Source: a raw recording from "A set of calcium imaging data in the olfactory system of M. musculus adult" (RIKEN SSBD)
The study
In vivo two-photon GCaMP imaging at several levels of the adult mouse olfactory system, comparing activity during nasal airflow (natural breathing, artificial sniffing or continuous flow) and during odors at several dilutions.

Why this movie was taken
It is one trial of a concentration series that includes valeraldehyde, benzaldehyde and no-odor blank trials, collected to compare odors and dilutions. A living, tracheotomized mouse is artificially sniffed, one cycle per 0.6 s (inferred). GCaMP3 reports calcium in mitral/tufted cells of the olfactory bulb, probably their dendrites in glomeruli (inferred; nothing is labelled in the frames). Odor: valeraldehyde 1:300, read from the file label. Stimulus times were not recorded; onset near 55 s is an estimate, and offset is unknown. Both panels show the same 501 x 24 µm strip. Top: gray fluorescence. Bottom: dF/F against the mean of 48-53 s (black no change; red +30%, yellow +80%, white +150% or more; blue -25%, cyan -50%), blurred 4 µm, offset not subtracted. Frames are 0.111 s apart, each the mean of 3 scans, covering 48.0-69.8 s of a 73 s recording. There is no motion or bleaching correction, so drift or movement can mimic signal.

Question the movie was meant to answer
Does fluorescence along the strip change around the estimated odor time or with the sniff cycle, and if so where, when and in which direction?

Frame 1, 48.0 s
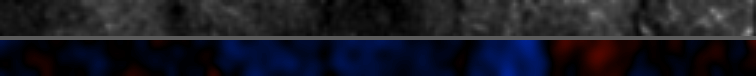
The strip probably crosses several glomeruli of the olfactory bulb. In each, axons of olfactory sensory neurons that express the same receptor release glutamate onto the apical dendrites of mitral and tufted cells. Spikes and synaptic input raise calcium in those dendrites, and GCaMP3 reports it with a lag of a few tenths of a second. Local periglomerular and short-axon cells can also inhibit them. In other work, airflow alone drives many glomeruli, partly because sensory neurons respond to mechanical force, so each 0.6 s artificial sniff may impose its own rhythm, shifted in phase from one glomerulus to the next. Valeraldehyde at 1:300 then tests how odor input adds to, reshapes or suppresses that rhythm.

The bulb is now in its pre-odor state, yet it is not uniform. Mottled, neuropil-like fluorescence is interrupted by dark gaps, perhaps vessels or cell-rich borders. Three patches, roughly 50 to 80 µm wide and so glomerulus-sized, sit below their own 5 s mean, the most compact of them most strongly, while its immediate neighbour sits modestly above. Since that mean spans about eight sniffs, the dendrites may simply be at different sniff phases. Tissue movement or noise remains possible, and one frame cannot show a rhythm.

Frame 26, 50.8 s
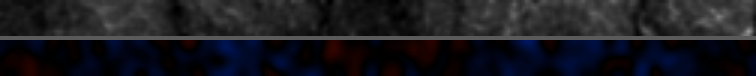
The artificial sniff is already pacing part of the bulb before any odor. Dendrites in the compact patch, probably one glomerulus about 50 µm wide, crest 7-13% above their mean at 48.2, 48.8, 49.4 and 50.1 s and more weakly at 50.7 s, with troughs 5-8% below it in between. That is one cycle per 0.6 s, so calcium oscillates without climbing anywhere. The dim neuropil on its central side follows at about half that amplitude, and the end region follows weakly. Airflow is the probable drive, since respiratory locking in the bulb is thought to originate mainly in the pressure sensitivity of olfactory sensory neurons (PMC8007577).

The adjacent patch on the other side shows no clear 0.6 s cycle, nor does the broad patch between the dark gaps. Its opposite swing at 49.3 s therefore shows weak coupling to the sniff, rather than a proven opposite phase. The rhythm fades within about 20 µm at that border while fine processes stay in place to well under a micrometre, so movement is a poor explanation. A blank trial of the same strip shows the same rhythm in the same units.

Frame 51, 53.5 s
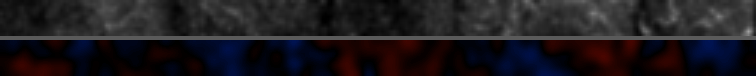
The airflow rhythm continues, and slower events ride on it in single units. Dendrites in the compact patch crest at 51.2, 51.9, 52.5 and 53.1 s and sink 6-10% below their mean in between, so each 0.6 s sniff still delivers input there. The centre of the strip crests at nearly the same moments by about 5%, but the last crest reaches 15% at 53.1 s, the strongest rise of this unit so far, and is mostly gone by 53.5 s. One sniff can therefore excite a glomerulus well beyond its usual response.

The roughly 90 µm patch between two dark gaps behaves differently. Its dendrites stay 4-8% above baseline from about 51.6 to 52.0 s, remain slightly raised to 52.6 s, and are 3-6% below by 52.8-53.0 s, with no clear sniff cycle. Because the event fills the patch and stops at its borders, dendrites sharing one receptor's input are probably driven together, by spontaneous sensory firing or changing local inhibition.

The central rise precedes the estimated odor onset and does not persist. Blank trials show similar isolated rises of about 20%, so it is not evidence of odor.

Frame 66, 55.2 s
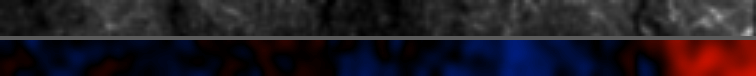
The dendrites in one glomerulus-sized region at the end of the strip have just begun their strongest calcium rise so far, close to the estimated odor onset. They rise only about 3-4% with the preceding sniff at 54.9-55.0 s, return to baseline at 55.1 s, then jump to nearly 20% above it at 55.2 s, well beyond their earlier range. The rise stops near the dark gap, and the fine processes brighten in place. Valeraldehyde-sensitive sensory neurons may be starting to release glutamate here, since a blank trial of the same strip shows no jump in this region at this time; one frame cannot yet show that the signal lasts.

Most other units complete an ordinary airflow cycle. The compact patch crests near 10% above its mean at 54.9 s, about 0.6 s after its previous crest, and falls to about 7% below by 55.2 s. The broad patch and central neuropil rise by about 4-7%, while the stretch beside the responding region does not. Rise and fall match the preceding sniffs in size and speed, so this is probably airflow input ending, not movement in depth and not odor-evoked inhibition.

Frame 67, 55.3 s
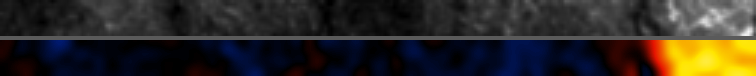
The dendrites in the end glomerulus are now strongly activated: calcium signal climbs from about 20% to 70-80% above baseline in roughly 0.1 s, about ten times any earlier airflow-period fluctuation there. Valeraldehyde reaching sensitive sensory neurons is the likeliest cause. The same region jumps at the same time in trials at 1:100 and 1:900, but not in a blank trial. The fine processes brighten in place while the rest of the strip stays near or slightly below baseline, so tissue movement is a poor explanation.

The whole visible part of this region, about 65 µm, rises almost together and falls off steeply at the dark gap, as expected if its dendrites share input from one receptor type. In other work, glutamate spillover and gap junctions between sister mitral and tufted cells help synchronize them, and may do so here. The faint rise just across the gap may be out-of-focus light. The other glomeruli show neither recruitment nor clear inhibition yet.

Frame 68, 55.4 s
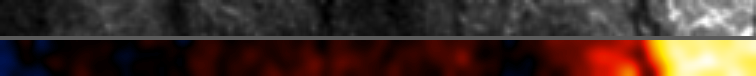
The odor-time response now spreads beyond one glomerulus. Dendrites in the end glomerulus keep gaining calcium, from 70-80% to roughly 100-120% above baseline, and their fine processes brighten further. Across the dark gap, the neighbouring neuropil jumps from near baseline to about 30%, reaching perhaps 40-45% at one edge of the strip, some 0.2 s after the first region began its steep rise.

The gap between them rises less than this neighbour, which weakens my earlier reading of out-of-focus light: scattered signal should fade with distance rather than form a second peak. A second glomerulus is probably being recruited, perhaps because its receptor is less sensitive to valeraldehyde or its input arrives later in the sniff. Spillover from the first is less likely but not excluded.

Most other dendrites rise only about 5-10%, within their pre-odor range and about 0.5 s after the previous broad pulse. That could be sniff drive or movement, and they show no clear inhibition.

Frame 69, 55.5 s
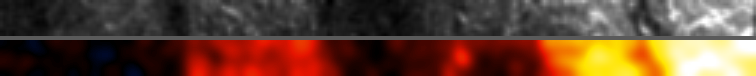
Valeraldehyde's likely response now includes a third, separate glomerulus-sized unit. Dendrites in the roughly 95 µm patch between two dark gaps rise from about 5-10% to 25-30% above baseline in 0.1 s, filling the patch and stopping near its borders. About 140 µm of mostly near-baseline neuropil separates it from the second responding region, so spreading transmitter is a poor explanation; its receptor input probably arrives later or is weaker. This patch also fluctuated before the odor, and one frame cannot exclude a strong sniff-driven transient.

The second region climbs from about 30-45% to 70-80%, strengthening the case for its own recruitment, while the end glomerulus approaches 150% and is still gaining calcium. The staggered onsets, over about 0.3 s, fit within one inferred sniff. A spot about 15 µm across also reaches about 30%, perhaps a cell body or dendritic tuft. The far end stays near baseline, so recruitment is selective, without clear inhibition.

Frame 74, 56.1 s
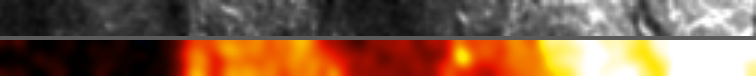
The valeraldehyde-time response persists and now grows in a second step, probably with the next sniff. Dendrites in the third glomerular patch peak near 45% above baseline at 55.6 s, ease to about 30-35% by 55.9-56.0 s, then return to about 50% at 56.1 s. The second region holds near 90-110%, then reaches about 130%. The end glomerulus reaches the dF/F display limit, but its fluorescence still shows the same second step, dipping slightly at 55.6 s and then climbing to a new maximum at 56.0-56.1 s. This persistence makes an isolated sniff transient an unlikely explanation for the third patch.

A roughly 55 µm stretch beside the second region, the compact patch that followed the airflow rhythm, joins late: it stays within about 10% of baseline through 55.9 s, then reaches about 45% within 0.2 s. Its dendrites may receive weaker input that needs another odor-laden sniff; at 1:100 the same unit is already rising by 55.4 s, which supports that. The small spot also brightens to about 70%, in place. The dim central neuropil gains 15-20% on this sniff, more than it usually gained with airflow alone.

The far end stays near baseline, without clear inhibition.

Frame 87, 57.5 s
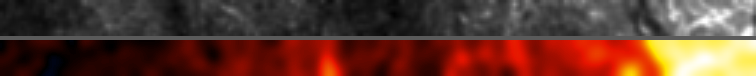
Calcium falls unevenly across the recruited glomeruli while each sniff still renews excitation. Dendrites in the third patch first gain more, reaching about 70% above baseline at 56.3 s. They fall to about 35% by 56.5-56.7 s, rebound to about 40% near 56.8 s, one sniff after the peak, then drop to about 14% by 57.1 s. The second region declines from about 145% to 25-30% by 57.5 s. The late-recruited stretch instead holds its gain for three sniffs, cresting at about 45-55% at 56.2, 56.7 and 57.3 s, and is near 20% by 57.5 s. The end glomerulus stays above about 125%, and its fluorescence crests on the same sniffs.

Odor is probably still present, because in stronger odor trials of this strip driven units hold until about 61.4 s and then drop together. Receptor adaptation, presynaptic inhibition or periglomerular inhibition could therefore be reducing the weaker inputs first.

Spots about 12-15 µm across at two glomerular borders remain higher than their surroundings, perhaps external tufted cell bodies or dendritic tufts. The far end stays near baseline, so this decline reflects fading excitation, without suppression below rest.

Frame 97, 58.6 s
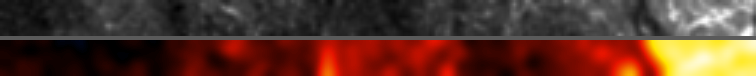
The end glomerulus now shows the sniff rhythm clearly within its odor response, as its calcium is no longer always near the display limit. Its dendrites reach about 145% above baseline at 57.7-57.8 s, dip to about 110% at 58.1 s, climb again to about 140% by 58.4 s and dip to about 113% by 58.6 s. Peaks and troughs recur 0.6 s apart, as expected if each inhalation renews excitation.

The late-recruited stretch keeps the same rhythm but with shrinking crests, about 32% at 57.8 s and 19% at 58.4 s, falling to about 8% by 58.6 s. Its troughs come slightly after those of the end glomerulus, which suggests that strong odor input acts earlier in each cycle. The third patch follows less reliably: it rebounds to about 22% at 57.7-57.8 s, falls below 10% by 58.3 s and recovers only to about 13%. In the weaker units the odor-driven part of the input is probably fading through adaptation or inhibition, leaving the airflow cycle. The dim neuropil near the centre stays at about 20% at 58.6 s, so a uniform focus shift cannot explain these changes.

The two border spots persist at about 40-50% and 60-80%, supporting separate cells or tufts. The far end stays near baseline.

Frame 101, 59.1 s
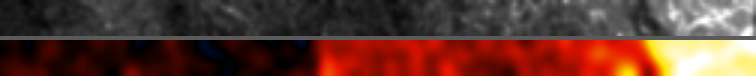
The next sniff re-excites most recruited glomeruli, but the third patch no longer follows. Dendrites in the end glomerulus climb from about 113% to about 140% above baseline by 59.0 s, about 0.6 s after their 58.4 s crest, so valeraldehyde-sensitive input is probably still being renewed.

The late-recruited stretch passes through its trough, at about resting level, near 58.7 s and rebounds to nearly 20% by 59.1 s, on its usual sniff schedule. The second region gains from about 20% to 30% just as that trough begins, then stays at 24-29%. It has shown little sniff locking before the odor, so the opposite changes at this border probably reflect one unit that follows the sniff beside one that hardly does. The trough needs no inhibition to explain it, since airflow alone produced troughs of similar depth.

The third patch sinks to baseline while the adjoining neuropil, up to about 85 µm wide, rises from about 11% to 22%. That sharp step makes my earlier scattered-light explanation for this neuropil unnecessary: it also follows the sniff without odor and is probably another glomerulus with weak input.

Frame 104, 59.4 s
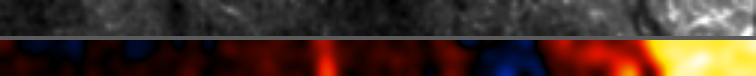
Most glomeruli enter the falling phase of the sniff, and the late-recruited stretch goes furthest. Its dendrites drop from nearly 20% above rest to about 4% below on average by 59.4 s, starting from a small spot and then filling the stretch. The previous trough came about one sniff earlier, at rest, so the cycle continues on a slightly lower level. This trough is shallower than those before the odor, so withdrawal of airflow drive between inhalations is enough to explain it, without added inhibition.

The 85 µm neuropil falls from about 22% to 5% in 0.3 s, erasing its step against the third patch, which stays near rest. A fall of this speed also occurs in the airflow rhythm, so it needs no movement. Dendrites in the second region ease to 17-25%. The end glomerulus bottoms first, near 96% at 59.3 s, and is already at about 110% by 59.4 s while the weaker units still sink. Its valeraldehyde-sensitive excitation therefore persists and probably arrives about 0.1 s earlier in the cycle. The two border spots stay bright while their surroundings fall, again suggesting separate elements.

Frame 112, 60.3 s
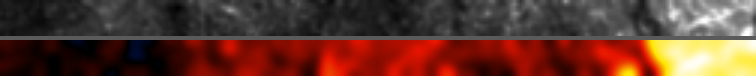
Sniff-linked excitation returns twice in the weaker glomeruli. The 85 µm neuropil climbs to about 15% above rest at 59.7 s, sinks to about 8% by 60.0 s, then reaches 20-25% by 60.3 s. The late-recruited stretch follows the same sniffs, cresting at 12% and 16%, with a trough at about rest at 60.0 s, 0.6 s after the last. Its crests and troughs now sit only a little above those of the pre-odor period, so airflow probably supplies most of its drive again.

The third patch stays slightly raised during the first rise, then builds to about 15% by 60.3 s, so my earlier reading that it no longer follows was premature. Its input is probably weak and irregular. It stays slightly raised at 60.0 s while its neighbours fall, which a uniform focus shift would not produce.

Dendrites in the end glomerulus crest near 133% at 59.6 s, ease to about 98% at 59.8 s and rebound to about 130% at 60.2 s, so strong drive continues and still turns about 0.1 s before the weaker units. The second region holds near 12-18% without a clear cycle. The far end stays near baseline.

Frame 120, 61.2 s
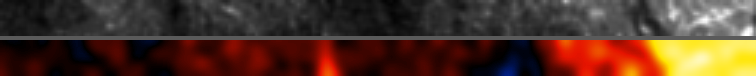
The glomeruli cycle with the inferred sniff, and the strongly driven one leads. The end glomerulus bottoms near 90% at 60.5 s, is already recovering at 60.6 s, reaches about 125% by 60.8 s, and falls to about 90% again by 61.1 s. Dendrites in the late-recruited stretch bottom about 0.1 s later, at 4% below rest at 60.6 s, crest at 15% at 60.8 s and are back at rest by 61.2 s, with the low starting around the same small spot. Its regular return suggests input that is renewed and withdrawn with each sniff. The lead, absent before the odor, probably reflects stronger valeraldehyde-sensitive input reaching threshold earlier.

The second region strengthens from about 17% to 35% by 61.1 s while the late-recruited stretch beside it falls, so a uniform focus shift cannot explain both. Renewed odor drive, or easing adaptation or presynaptic inhibition, could produce this. The same region also drifts by up to 30% in a blank trial, so a spontaneous rise is equally possible.

The 85 µm neuropil rebounds only to about 15% at 60.8 s, suggesting weaker drive on that sniff. The third patch stays slightly raised, and the far end near baseline.

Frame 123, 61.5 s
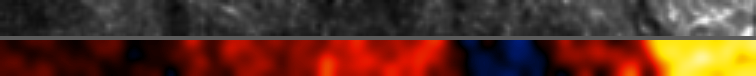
The late-recruited stretch fails to rebound with a sniff that still excites its neighbours. Dendrites in the 85 µm neuropil climb from about 7% to 26% above rest by 61.5 s, about 0.6 s after their last crest, so their input is renewed. The third patch rises with them, but only to about 16%. Across the dark gap, the stretch stays about 1% below rest when its crest is due at 61.4 s, then sinks to about 5% below, with the deepest part spreading from the small spot.

The odor is probably ending now: in trials of this strip with 1:100 valeraldehyde and with benzaldehyde, strongly driven units begin to collapse together at about 61.3-61.5 s. The missing crest may therefore mark loss of the last odor drive, plus inhibition that outlasts it. Airflow itself has not stopped, since the neighbours follow this sniff, and a uniform focus shift would not produce these opposite changes.

The second region falls from about 30% to 14%, so its strengthening was transient. Dendrites in the end glomerulus crest at about 122% at 61.3 s, one sniff after 60.8 s, and ease to about 90%, so their excitation continues.

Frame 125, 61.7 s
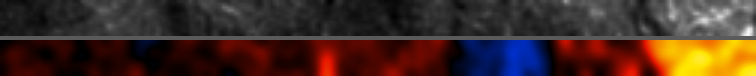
Dendrites in the late-recruited stretch sink to their lowest calcium so far, about 13% below rest on average and 17% below around the small spot. Before the odor its sniff troughs reached about 10% below, so this is only slightly deeper; what is new is that the preceding crest was lost as well. In the trial at 1:100 and in a benzaldehyde trial, the same unit is strongly excited until about 61.4 s and then settles about 15-20% below rest, whereas in a blank it keeps its usual rhythm. Suppression after the odor, by periglomerular or short-axon inhibition or by the cells' own after-hyperpolarization, is therefore more likely than random fluctuation.

Most other units fall too, as expected late in a sniff and at a likely odor offset: the 85 µm neuropil drops to about 10%, the third patch to about 6%, the second region to about 10%, and the end glomerulus to about 70%, its lowest since full recruitment. Fine processes keep their places and the border spots stay raised, so movement is a poor explanation.

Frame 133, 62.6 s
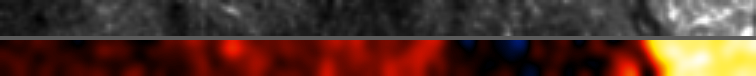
The end glomerulus stays strongly excited past the likely end of the odor, while the late-recruited stretch cycles at a lowered level. Dendrites in the end glomerulus recover to about 117% above rest by 61.9-62.0 s, dip to about 80% at 62.3 s, and return to about 117% by 62.6 s. Lingering valeraldehyde in the nose, slow receptor recovery or persistent circuit activity could maintain this, and each sniff still adds to it.

Dendrites in the late-recruited stretch rise from 13% below rest to 2% below at 62.1 s, sink to about 10% below at 62.4 s, and reach rest at 62.6 s. Each sniff thus still lifts calcium by about 10%, nearly as much as before the odor, but from a level that averages about 6% below rest. Airflow input has therefore not been withdrawn; inhibition or after-hyperpolarization more probably holds the level down.

The 85 µm neuropil follows both sniffs, reaching about 20%, whereas the third patch gains about 9% and then 14%. The second region holds near 15% to 62.3 s, then fades to about 5%, without a clear sniff cycle, so its opposition to the others is not a phase difference.

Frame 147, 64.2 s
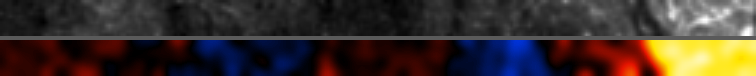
Dendrites in the third patch brighten once more, then lose calcium while their neighbour is re-excited. They stay near 8-10% above rest to 63.0 s, reach about 18% at 63.2-63.3 s, then fall steadily to about 4% below rest by 64.2 s. The 85 µm neuropil rises again to about 19% at 63.8 s, so the third patch probably misses that sniff, as it has often done; it is only loosely coupled to airflow, and a dip this small lies within its pre-odor range.

Dendrites in the late-recruited stretch keep the sniff rhythm on a lowered level, with troughs 8-12% below rest at 62.9, 63.6 and 64.2 s and crests only 3-4% above it. Its level averages a few percent below rest, so suppression persists but is easing. The second region beside it stays within about 2-8% above rest, nearly quiet.

The end glomerulus crests near 125% at 63.2 and 63.8 s and dips to 84-94% between, so it keeps a strong sniff-modulated excitation, and its average has even risen slightly since 62 s. Continued release from valeraldehyde-sensitive sensory axons, or persistent activity within the glomerulus, would both fit.

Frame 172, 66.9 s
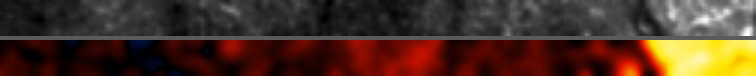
The late-recruited stretch comes out of its suppressed state, while the end glomerulus slowly loses excitation. Dendrites in the stretch follow every sniff, with crests 7-17% above rest at 64.4, 65.0, 65.6, 66.1 and 66.9 s and troughs 4-7% below it, so their average is back at or slightly above rest. This is again the pre-odor pattern of airflow drive; whatever inhibition or after-hyperpolarization held it down has worn off about 3 s after the likely odor offset.

The 85 µm neuropil shows the same crests, about 13-19%, and returns to near rest between some of them. The third patch recovers to about 8% by 64.5 s, so its input had not failed, then sits 3-7% below rest at 65.4-66.2 s, a slow dip like those before the odor.

The end glomerulus still cycles with the sniff, but its crests decline from about 127% at 64.4 s to about 111% at 66.8 s, and its troughs lie at 85-95%. Fading residual odor, adaptation or decaying circuit activity could each weaken it. The border spot beside the third patch has faded into its surroundings, whereas the one beside the end glomerulus remains near 50% and cycles with that glomerulus, so it probably shares its input.

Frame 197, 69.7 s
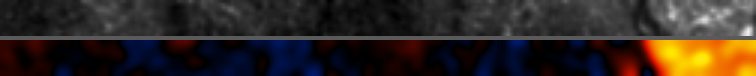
Dendrites in the end glomerulus are now clearly losing excitation, although they remain strongly active. Their sniff crests fall from about 105% above rest at 67.4 s to 100, 90 and 82% on the next three sniffs, and the troughs from 80% to about 45% at 69.5 s, the lowest since full recruitment; by 69.7 s calcium is rising again to about 60%. Each sniff still renews excitation, but less each time, as adaptation, inhibition or fading residual odor would all produce. Bleaching is a weak explanation because the far end stays at or slightly above rest.

The weaker units are back within their pre-odor range. The late-recruited stretch crests 7-12% above rest and dips 4-9% below it with each sniff, the same swing as before the odor, so it has left its suppressed state. The 85 µm neuropil crests with it by about 5-9%, while the third patch stays within about 6% of rest. The excitation these units gained near odor onset has not outlasted the end glomerulus's, fitting weaker receptor input. The border spot beside the end glomerulus falls with it, from about 45% to 12-20%.

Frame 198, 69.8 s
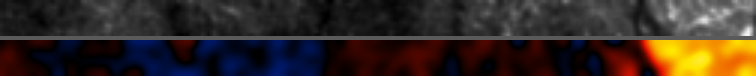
The bulb ends this record still in its odor-altered state, since dendrites in the end glomerulus hold about 70% above rest while the weaker units stay within their pre-odor range. All but the third patch are rising with a sniff: the end glomerulus gains about 5%, and the late-recruited stretch moves from about 2% below rest to 4% above. The 85 µm neuropil rises to about 6%. The third patch lies about 5% below rest and does not join, consistent with its loose coupling to airflow, but steps this small are no larger than earlier flicker.

Over the whole record, valeraldehyde probably recruited these units selectively, and one glomerulus stayed active for more than 14 s with sniff-spaced modulation. A blank trial of the same strip shows no such recruitment: its end region gains only about 10-15% between 56 and 61 s and returns to rest by about 63 s. Trials at 1:100 and 1:900 repeat the strong, prolonged response of this glomerulus. If odor delivery ended near 61.4 s, as other trials suggest, the excitation outlasted it by about 8 s; lingering odor, slow receptor recovery and persistent circuit activity cannot be separated here.

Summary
In each glomerulus, olfactory sensory axons sharing one receptor type excite mitral/tufted dendrites, which local interneurons can inhibit; GCaMP3 reports the resulting calcium with a lag. From 48.0 to 55.0 s, a compact patch, the dim neuropil beside it and, weakly, the end glomerulus cycled every 0.60 s, by up to about 10% around their means, probably reflecting airflow drive. Other patches hardly followed the sniff. At 55.2-55.4 s the end glomerulus rose from about 20% to over 100% above rest, and the second region followed. A third patch joined at 55.5 s, and the compact patch (the late-recruited stretch) by 56.0-56.1 s. The far end stayed near rest, so recruitment was selective.

Weaker units lost most of their gain from 56.5 to 58.6 s. The end glomerulus stayed strongly active, with crests every 0.6 s as each sniff renewed its input. Around 61.4 s, when the odor probably ended, the late-recruited stretch lost a crest and sank to about 13% below rest. It kept cycling at a lowered level until about 64 s, then regained its pre-odor rhythm. The end glomerulus outlasted the likely odor offset and weakened to about 70% by 69.8 s.

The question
The movie answers it largely. Calcium rises around the estimated odor time: first in the end glomerulus (55.2 s), then in the second region (55.4-55.5 s), the third patch (55.5 s) and the late-recruited stretch (56.0-56.1 s). A blank trial of the same strip shows no such recruitment, and trials at 1:100 and 1:900 start in the same glomerulus at the same time, so valeraldehyde is the probable cause. The increase persists only in the end glomerulus, apart from one spot at its border.

Sniff-period cycling runs through the whole record in the late-recruited stretch, the 85 µm neuropil and the end glomerulus, and it is present in the blank. The end glomerulus cycles in step with the stretch before the odor but leads it by about 0.1 s during it. The second region and third patch show little locking. In-plane movement stayed under 1 µm and the rhythm stops at glomerular borders, so movement is a poor explanation. Without a sniff trace, locking to inhalation itself is unproven.

The decrease in the late-recruited stretch is modest: its troughs exceed the pre-odor ones by only a few percent, but its crests also fell, for about 2.5 s. Stimulus times are still needed; offset near 61.4 s is inferred from a joint drop in other trials.

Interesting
1. The late-recruited stretch was suppressed after the likely odor offset, and more strongly where it had been more excited: about 15-17% below rest after 1:100 valeraldehyde and after benzaldehyde, about 6% here, not in the blank. At 1:900 it was barely excited, ran slightly low during the odor and showed no later suppression. Its sniff cycle survived here, so airflow input was not lost. After-hyperpolarization or inhibition recruited by its own activity would fit. Confidence in the suppression is moderate, in its cause low. Silencing periglomerular or short-axon cells while imaging sensory axon terminals would separate these.

2. Activation was staggered over nearly 1 s, and recruitment of the weaker units depends on dilution. From 1:100 to 1:300 to 1:900, peaks near onset fall from about 120 to 70 to 15% in the third patch and from 100 to 50 to about 12% in the late-recruited stretch, which also joins later at 1:300 than at 1:100, while the end glomerulus starts near 55.2 s each time. Receptor sensitivity probably sets this order. Confidence is moderate, with one trial per dilution.

3. Two spots about 12-15 µm across, at glomerular borders, stayed bright as their surroundings fell, and both were still distinct at 61.7 s. One faded by about 66 s; the other stayed near 50% then, cycling with the end glomerulus. In other work, odor-responsive juxtaglomerular cells cluster within about 20 µm of their glomerulus (PMC3578271). If GCaMP3 is confined to mitral/tufted cells, these may be external tufted cells or dendritic tufts. Confidence that they are distinct elements is moderate; their identity is unknown. A structural z-stack and sparse labelling would test this.

